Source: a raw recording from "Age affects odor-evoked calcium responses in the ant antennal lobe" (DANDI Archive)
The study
The authors image odour responses in the antennal lobe of living clonal raider ants (Ooceraea biroi) and ask whether odour coding differs between young, nurse-like adults (about two weeks old) and older, forager-like adults (about two months old). Ants get five general odorants, two alarm pheromones or paraffin oil solvent.

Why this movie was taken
It is one of many recordings across ages, odours and concentrations, not picked for what it shows. This worker is 61 days old and is given 3% ethylpyrazine, a general odorant, triggered from 2.4 to 7.4 s. GCaMP6s (brighter when calcium rises) is in the axons of Orco-positive olfactory sensory neurons in the glomeruli. Two-photon, right antennal lobe; up is lateral, right is anterior. Top row: mean of 4 planes, 25-70 µm deep; bottom row: mean of 4 planes, 85-130 µm. Left: fluorescence, contrast set per row. Right: dF/F against the first 3 volumes (dark grey no change, brighter a rise, black a fall). 40 volumes, 1.21 s apart, 0-47.18 s; 0.385 µm per pixel. Aligned in x and y only: depth shifts can cause flicker or mottling, bleaching can cause slow dimming, and glomeruli outside these planes are missed.

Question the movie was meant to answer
Does calcium in the glomeruli change around the odour, and if so where, when and for how long?

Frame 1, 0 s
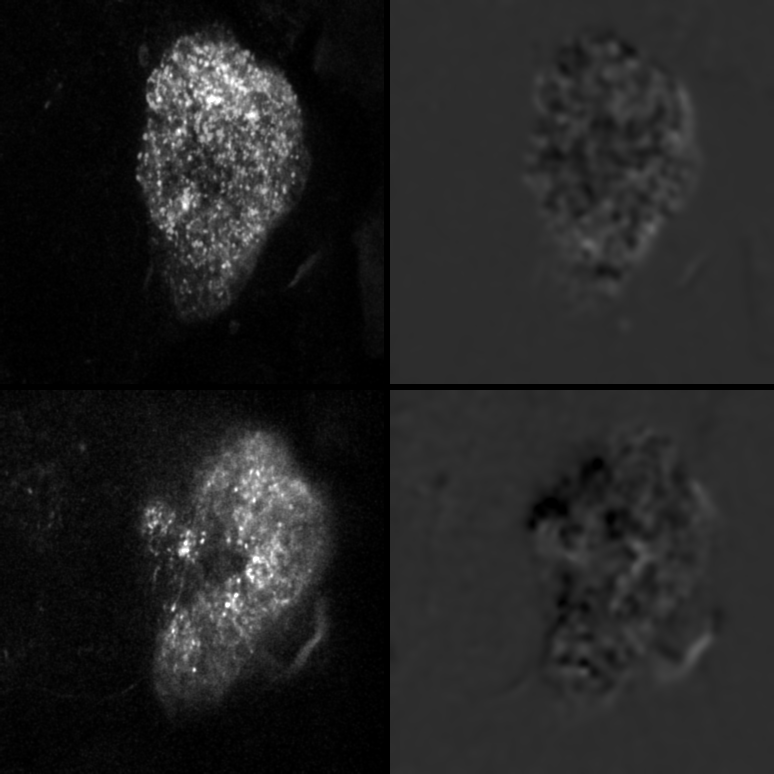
The film shows the right antennal lobe, the first odour-processing centre of the ant brain. Sensory neurons in the antenna carry odorant receptors paired with Orco, and their axons end here in glomeruli. From work in ants and other insects, axons sharing a receptor generally converge on the same glomerulus, so an odour's identity becomes a spatial pattern of active glomeruli. Spikes reaching the terminals open calcium channels, and calcium drives transmitter release onto projection neurons and local neurons. GCaMP6s therefore reports sensory input to the lobe, not its output. The experiment asks which glomeruli 3% ethylpyrazine recruits in this 61-day-old worker, and for how long.

The lobe is now at rest, before odour. Labelled axons fill the superficial neuropil densely; deeper, they surround a dark centre, probably a core of tracts and other neurites lacking GCaMP, with a small bright cluster at the posterior edge. Resting brightness reflects axon density and indicator level as well as calcium, so bright patches need not be active. The dF/F shows only fine mottling, without a glomerulus-sized rise. The black patches along the deep posterior edge and the thin anteromedial streak outside the lobe more likely reflect slight tissue movement, since this volume belongs to its own baseline.

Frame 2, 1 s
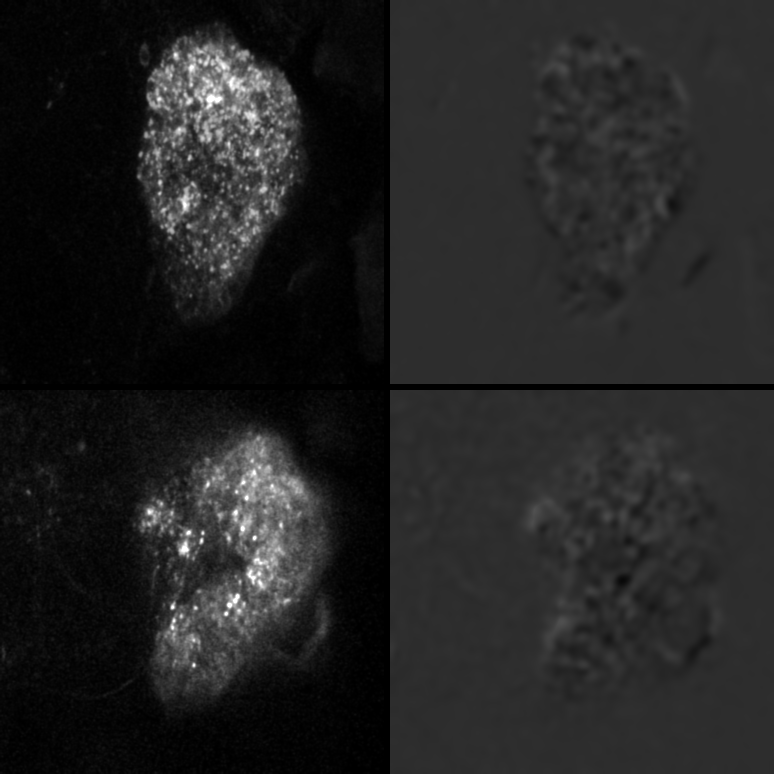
The sensory axons are still at rest about a second before the odour trigger, and no glomerulus has changed its calcium convincingly. The black patches along the deep posterior edge have gone, and labelled puncta now fill the gap between the small posterior cluster and the main neuropil. The streak outside the lobe, which is not glomerular tissue, has flipped from bright to dark in dF/F at the same time. Calcium entry into terminals would not alter both together, so the brain most likely shifted slightly in depth, bringing different axons into the imaged planes. This supports the earlier reading of movement.

The faint bright rim on the posterior cluster is no stronger than that flicker, so it is not evidence of spontaneous firing. Weak ongoing activity could still be present, because this volume is also part of the baseline and steady calcium would be subtracted. A real odour response should fill a glomerulus-sized patch and persist over several volumes.

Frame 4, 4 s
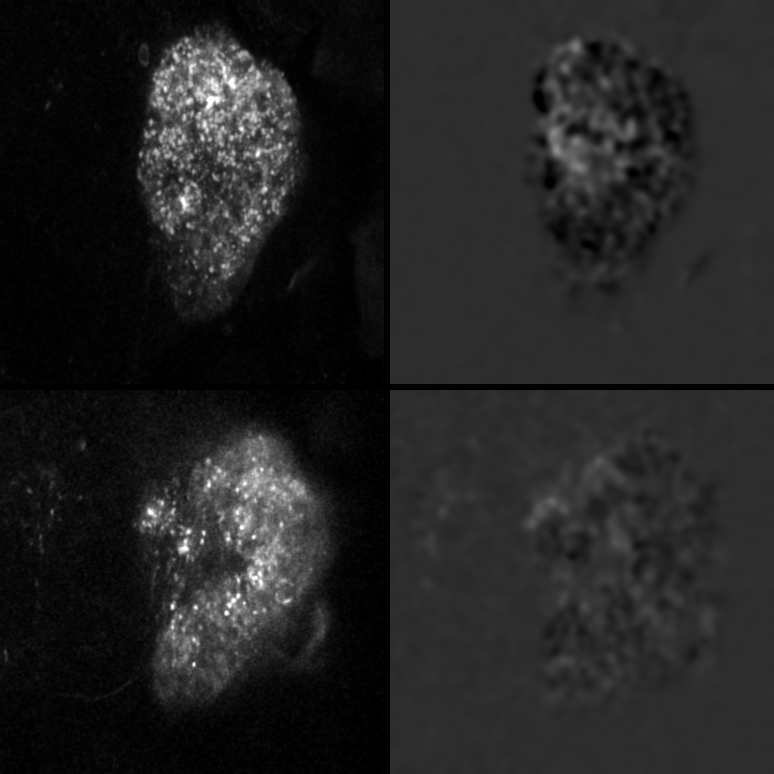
The sensory axons give no calcium rise that can be tied to ethylpyrazine in the first second after the trigger; the brain has most likely shifted in depth instead. In the superficial planes a brighter patch appears at the posterior side of the lobe, midway along its lateral-medial length. Axons driven by a shared receptor should brighten as one glomerulus while their neighbours stay unchanged. Here dark spots spread through the whole superficial neuropil and along its edges in the same volume, and its fine pattern of puncta matches the baseline less well. Both point to different axons entering these planes. The losses are too speckled to read as suppressed input.

A fainter patch was already present at the same place in the volume around the trigger, too early for a response. The deep glomeruli show no comparable rise. Posterior to the deep lobe, outside the glomeruli, fine beaded neurites become clearer, which could be calcium or a change of depth. The valve is also upstream of the ant, so odour may not yet have reached the antenna.

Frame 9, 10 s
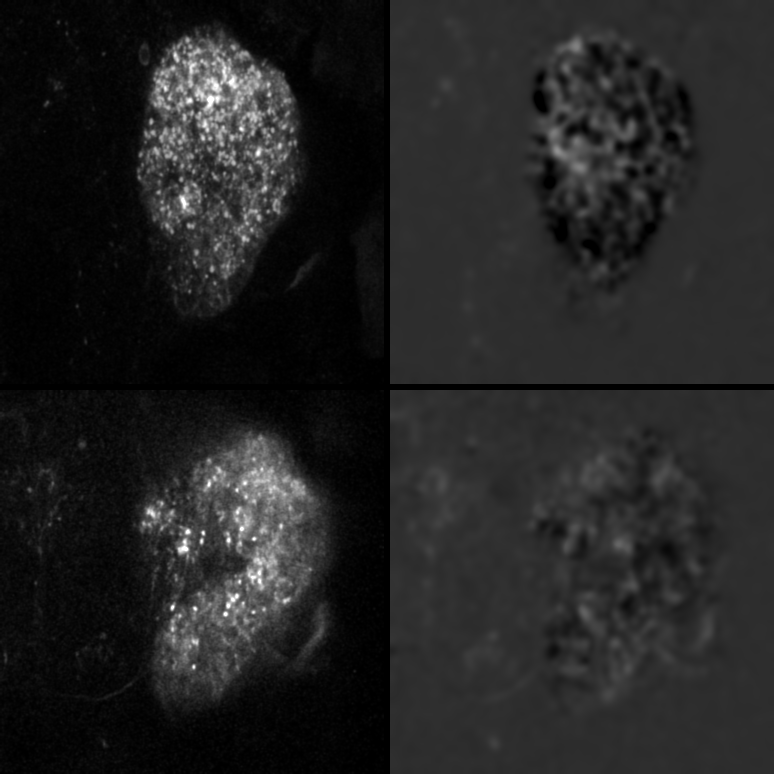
The sensory axons begin to respond near the end of this interval: calcium starts to rise in one small spot near the deep anterolateral edge. The spot stays within about 3% of rest through the odour, then brightens by about 7% at 8 s and 14% at 10 s, while the surrounding axons fall slightly. Receptor neurons tuned to ethylpyrazine are probably starting to fire. A start about six seconds after the trigger is slow for olfaction, but odour must travel to the antenna: in a recording from another ant in this study, 48% ethanol lifts calcium across the lobe only from about 7 s.

The posterior superficial patch neither builds during the odour nor fades after it. It strengthens and weakens with the surrounding dark mottling, as displaced axons would. The rim of the posterior cluster and the nearby deep posterolateral edge rise slightly, most at about 7 s, but this rise was already present around the trigger and is measured against a first volume in which that edge was dim, so it is poor evidence of input.

Faint beaded neurites posterior to the lobe also brighten during and just after the odour. Their identity is unknown, and similar neurites brighten when this ant is given ethanol, so this need not be specific to ethylpyrazine.

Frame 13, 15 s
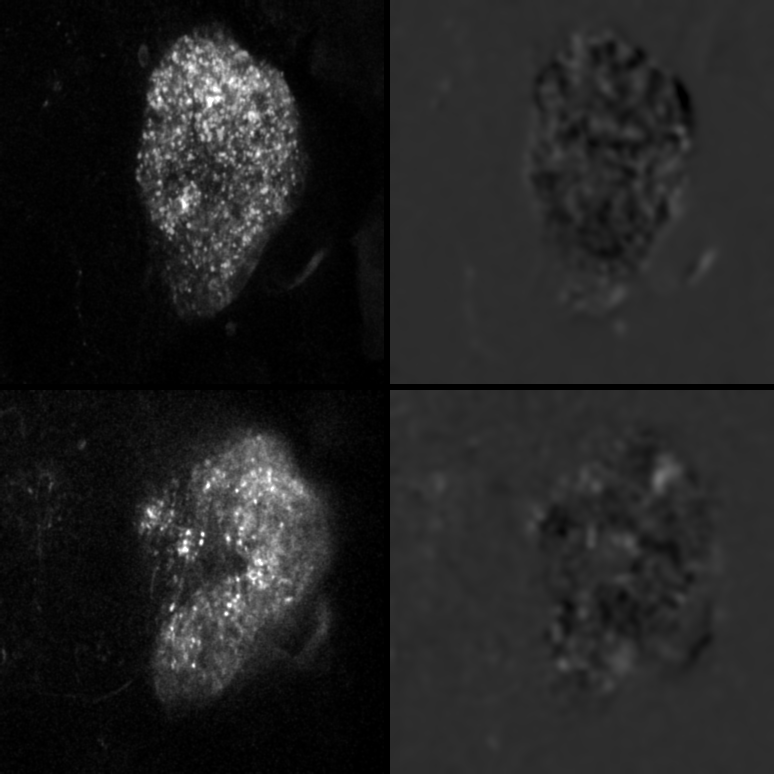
The sensory axons now show a clear local response: the deep anterolateral spot reaches about 28% above rest by 13 s and levels off, while the axons around it stay slightly below rest. It is about 7-8 µm across at half height, so it is probably one small glomerulus or part of one, filled by axons sharing a receptor that detects ethylpyrazine. The same spot rises with a similar delay in another ethylpyrazine recording from this ant, and a comparable anterolateral spot does so in two other 61-day-old ants. This ant's ethanol recording shows no such delayed rise there, although a depth jump at odour onset makes that comparison weaker. Repetition across trials and animals argues against spontaneous firing or chance displacement.

The superficial axons show no response. The posterior patch holds until about 13 s, then disappears within one volume together with most of the dark mottling, while the streak outside the lobe turns from dark to bright. Calcium clearance could dim a patch but would not restore the surrounding losses, so the brain most likely moved back toward its baseline depth. The deep spot keeps its brightness through that movement. The beaded neurites posterior to the lobe begin to fade.

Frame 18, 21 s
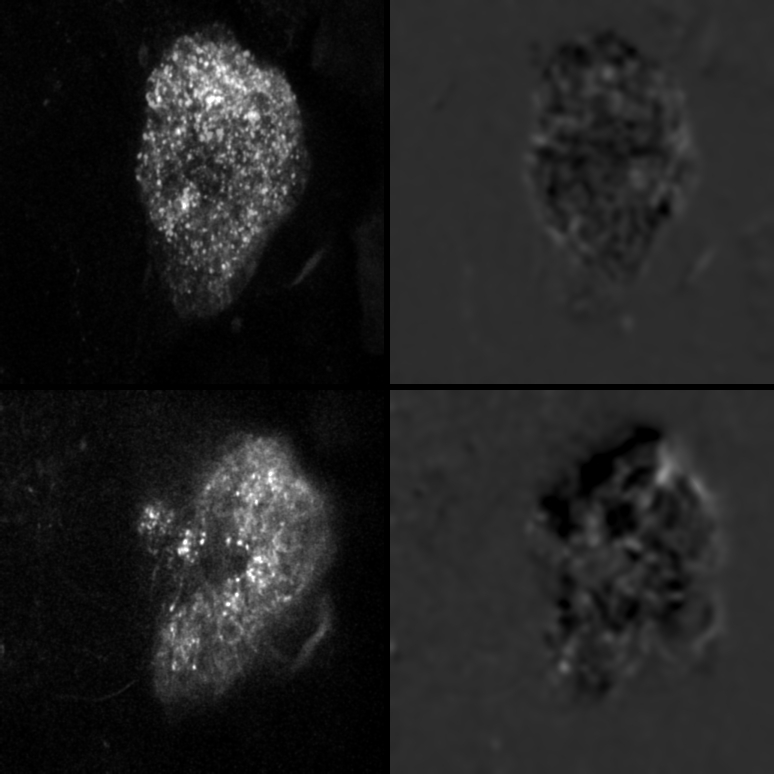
The ethylpyrazine-sensitive axons hold a plateau, with calcium in the deep anterolateral glomerulus 26-34% above rest some 8 to 13 s after the trigger ended. GCaMP6s itself lets go of calcium within about a second (rate 1-5 per second at 20 °C; PMC5138832), so the plateau needs continued calcium entry. Odour lingering around the antenna would do this. Receptor neurons may also fire on after the pulse: in flies, strong odour leaves them firing for several seconds (PMC4994068). The spot stays compact until 19 s while the mottling around it and the streak outside the lobe change from volume to volume, as expected of calcium in fixed terminals rather than of tissue sliding through the planes.

At 21 s a larger movement is added. Fluorescence drops along the whole posterolateral edge as the anterior edge brightens, and the unlabelled core looks wider. Paired loss and gain at opposite borders fits displaced tissue, not suppressed input at one side. The responding spot now runs into the bright rim, so its outline is less certain, but its signal is already at this level before the movement. Superficial axons show only mottling.

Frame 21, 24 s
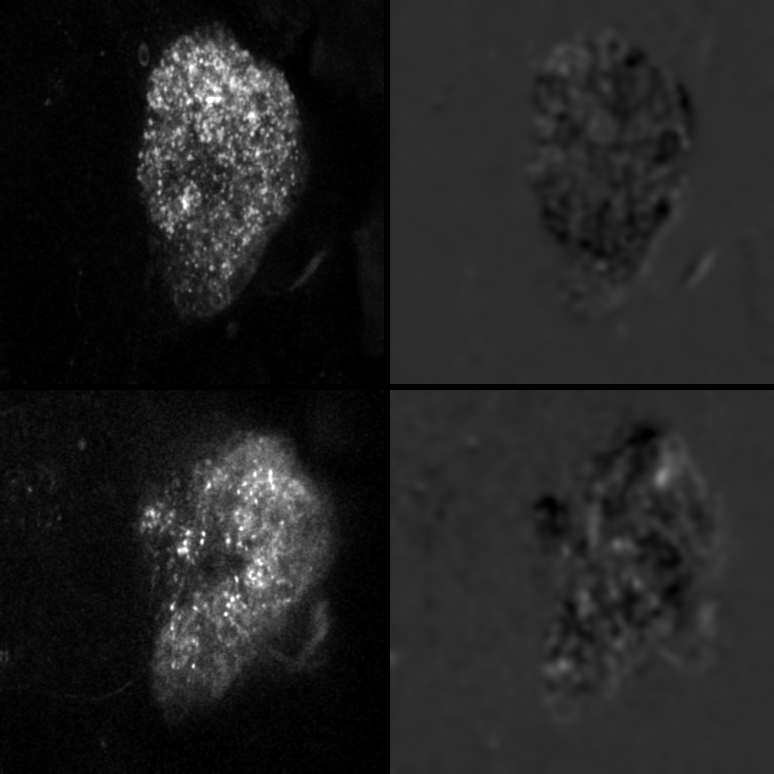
The ethylpyrazine-sensitive axons stay active, with calcium in the deep anterolateral glomerulus still about a third above rest 14 to 17 s after the trigger ended. Around this steady signal the brain moves: the deep posterolateral loss partly reverses at 22 s, returns at 23 s and is nearly gone by 24 s, when puncta refill the gap beside the posterior cluster. Terminals would be unlikely to lose and regain calcium along a whole border this fast, so the brain is probably rocking in depth, perhaps driven by muscles or haemolymph pulsation in the living head.

The glomerulus keeps its brightness through these swings, and stands apart from the rim at 22 s. At 24 s the rest of the deep lobe again matches its baseline pattern well, yet the rise is undiminished; a change of depth would have removed it with the other differences. Superficial mottling eases without revealing an active glomerulus, so the visible response remains confined to one place.

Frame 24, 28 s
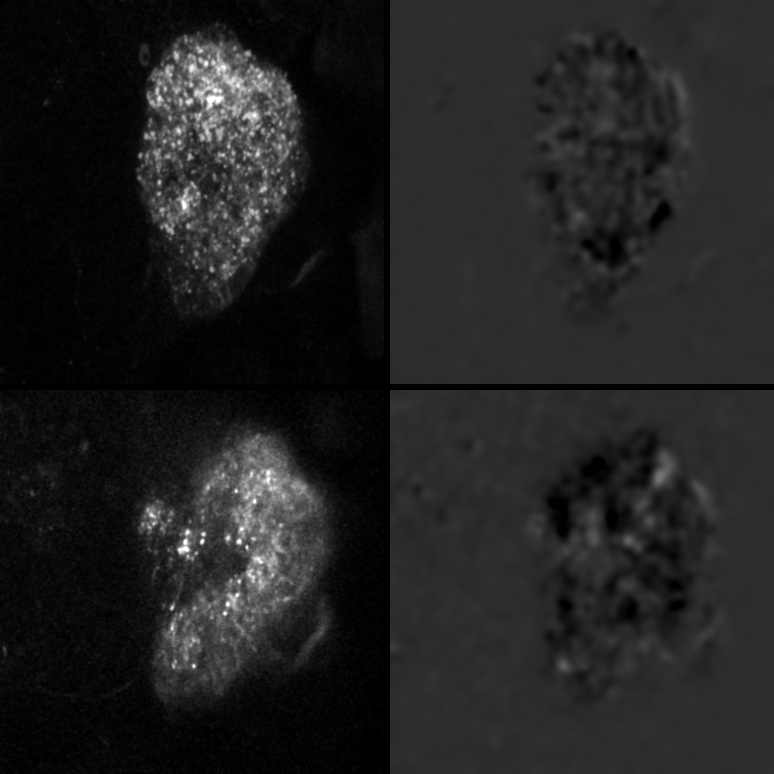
The ethylpyrazine-sensitive axons are still responding, with calcium in the deep anterolateral glomerulus about 30% above rest 17 to 21 s after the trigger ended, close to its earlier plateau. A rise held this long is more likely renewed by odour remaining at the antenna, or by lasting receptor-neuron firing, than left over from the pulse. The spot looks slightly more diffuse at 28 s, and a loss lies directly against it, but its brightness has barely changed, so displacement at its edge is blurring a real calcium signal.

Elsewhere the deep anterior neuropil beside the core darkens in an arc at 25 to 27 s. Local neurons inhibit receptor-neuron terminals presynaptically in flies (PMC4994068), but the streak outside the lobe darkens too, and by 28 s the arc has broken up while loss returns along the posterolateral edge. The gap beside the posterior cluster empties of puncta again, so the brain probably continues to shift in depth. Superficial losses, mildest at 27 s, regroup medially by 28 s without an active glomerulus.

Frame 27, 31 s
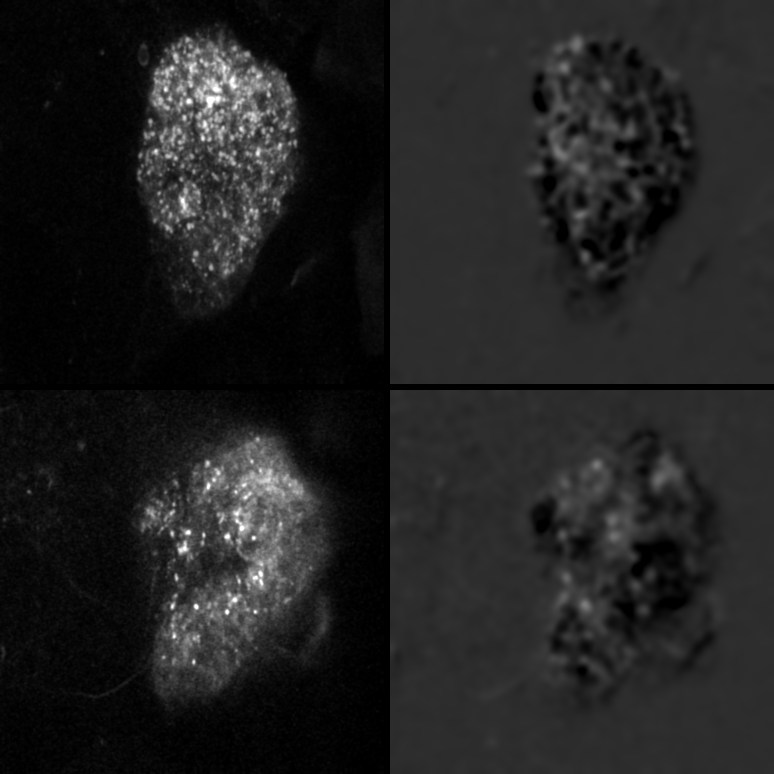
The calcium response of the ethylpyrazine-sensitive axons begins to decline, 21 to 24 s after the trigger ended. The deep anterolateral glomerulus falls from about 27% above rest at 29 s to 19-24% at 30 to 31 s. Fewer spikes would then be reaching these terminals, as expected if odour is clearing or the receptors are adapting. Movement makes the exact course uncertain: the spot narrows at 29 s, lies beside a bright rim at 30 s and looks broader at 31 s.

The deep posterolateral losses persist through 30 s, then turn into a mild rise within one volume as puncta refill the gap beside the posterior cluster. A rounded, probably glomerular outline comes into view anterior to the core, and a fine neurite sharpens beyond the posteromedial edge. Changing calcium would not bring in new anatomy, so different tissue has most likely entered these planes, and the posterolateral rise is not good evidence of firing. Speckled losses strengthen abruptly among the superficial axons at 31 s, without the coherent boundary expected if one glomerulus were inhibited.

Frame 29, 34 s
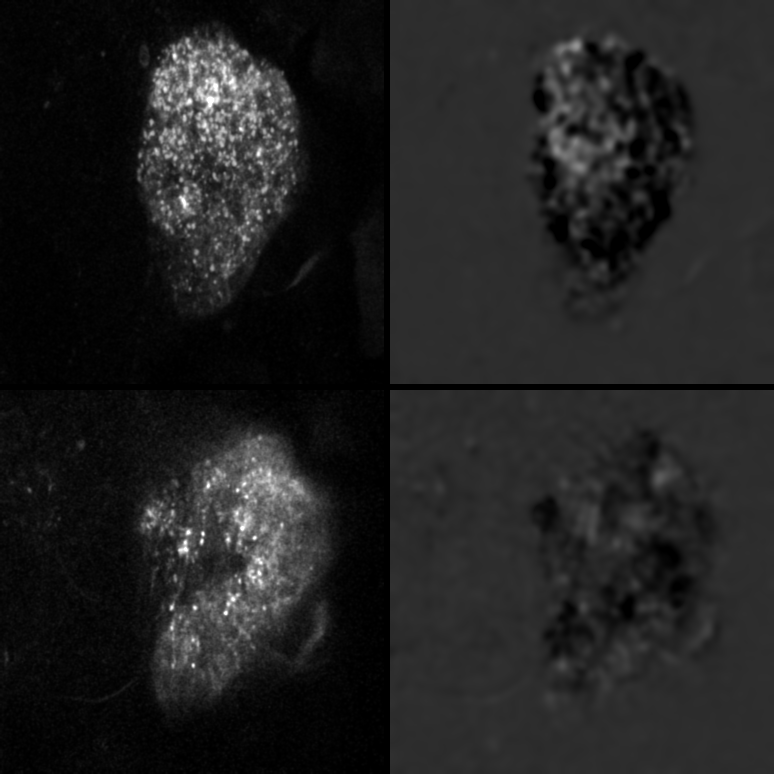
The ethylpyrazine response continues to fade slowly in the deep anterolateral glomerulus, from about 23% above rest at 33 s to 18% at 34 s, 25 to 27 s after the trigger ended. Movement around it is large: the posterolateral rise and the loss anterior to the core both strengthen at 33 s, and by 34 s the rise has gone and the loss has eased. The glomerular outline and the neurite beyond the posteromedial edge fade as well. Calcium clearance could dim active terminals but would not restore neighbouring losses and change the anatomy in step, so the brain has probably moved partway back toward its baseline depth.

That return makes 34 s a useful comparison. The deep lobe again resembles its pattern at rest, and the glomerulus is compact and still brighter than before odour, but by only about half as much as at 21 to 24 s. Its terminals therefore appear to be losing calcium gradually, although a persistent loss at the posterior cluster suggests realignment is incomplete.

Superficial axons brighten at 34 s in the posterior patch seen during the odour, amid strong anterior and medial losses. Its return so long after odour, with the same losses around it, again fits displaced axons.

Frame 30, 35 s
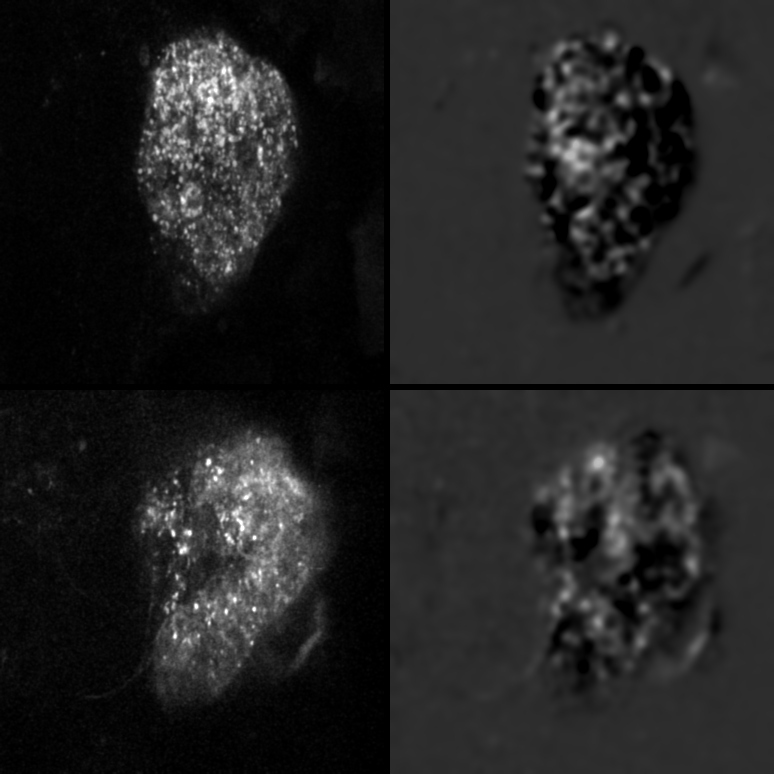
The lobe moves strongly at 35 s, 28 s after the trigger ended, while calcium in the ethylpyrazine-sensitive glomerulus is still about 20% above rest. The superficial planes lose the labelled axons at the medial tip and the streak beside the lobe, while the deep planes show that streak more sharply. The rounded outline anterior to the core and the fine posteromedial neurite also return. Such coordinated anatomical change is best explained by the brain shifting in depth, probably sinking so that both sets of planes sample shallower tissue. The return towards baseline at 34 s was therefore brief.

The deep anterolateral spot can no longer be outlined: it merges into an arch of brighter axons running down the anterior edge, broken by losses. Nothing suggests that more glomeruli have been recruited, because the arch appears within one volume together with the movement. Brightness in this volume is a poor guide to firing, and the responding glomerulus is best judged when the lobe is nearer its baseline depth. The superficial posterior patch brightens, but strong anterior losses deepen alongside it, so it too is poor evidence of firing.

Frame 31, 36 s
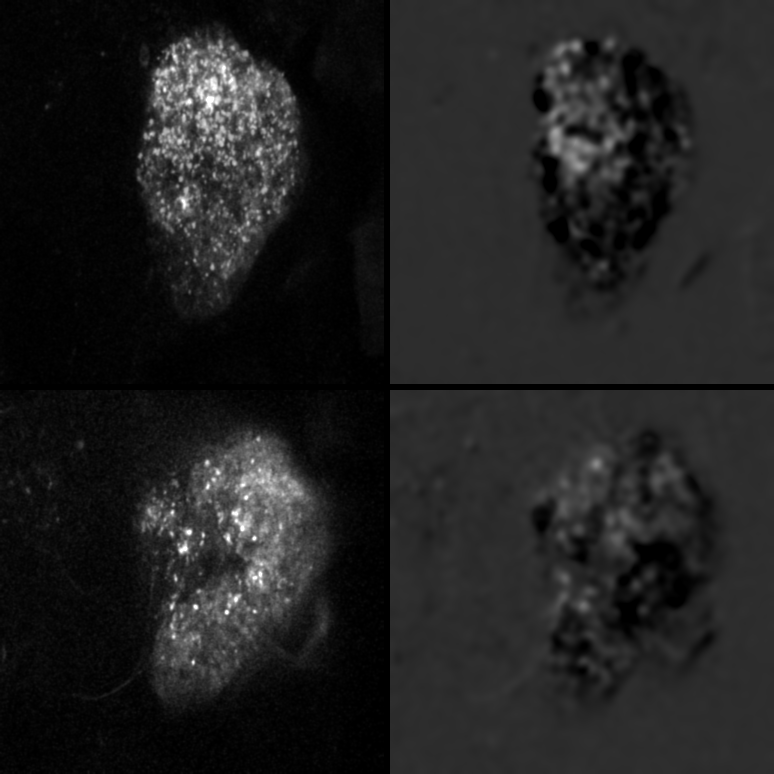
The ethylpyrazine-sensitive axons are still slightly above their resting calcium, roughly 13% in the deep anterolateral glomerulus 29 s after the trigger ended, but the rise is now diffuse and hard to separate from displaced axons. The brain has probably moved partway back from its displacement at 35 s. Labelled axons refill the superficial medial tip, while the sharp streak beside the deep lobe gives way to a fainter loop and the rounded outline anterior to the core fades. The fine posteromedial neurite remains, however, so the tissue has not simply returned to its baseline depth and may also have tilted.

In the deep planes, most rises weaken together. Meanwhile the loss anterior to the core consolidates into one large patch as the dark core appears to extend towards it. Presynaptic inhibition could lower calcium there, but unlabelled core tissue entering these planes fits better. The superficial posterior patch persists beside strong losses, so it remains weak evidence of firing.

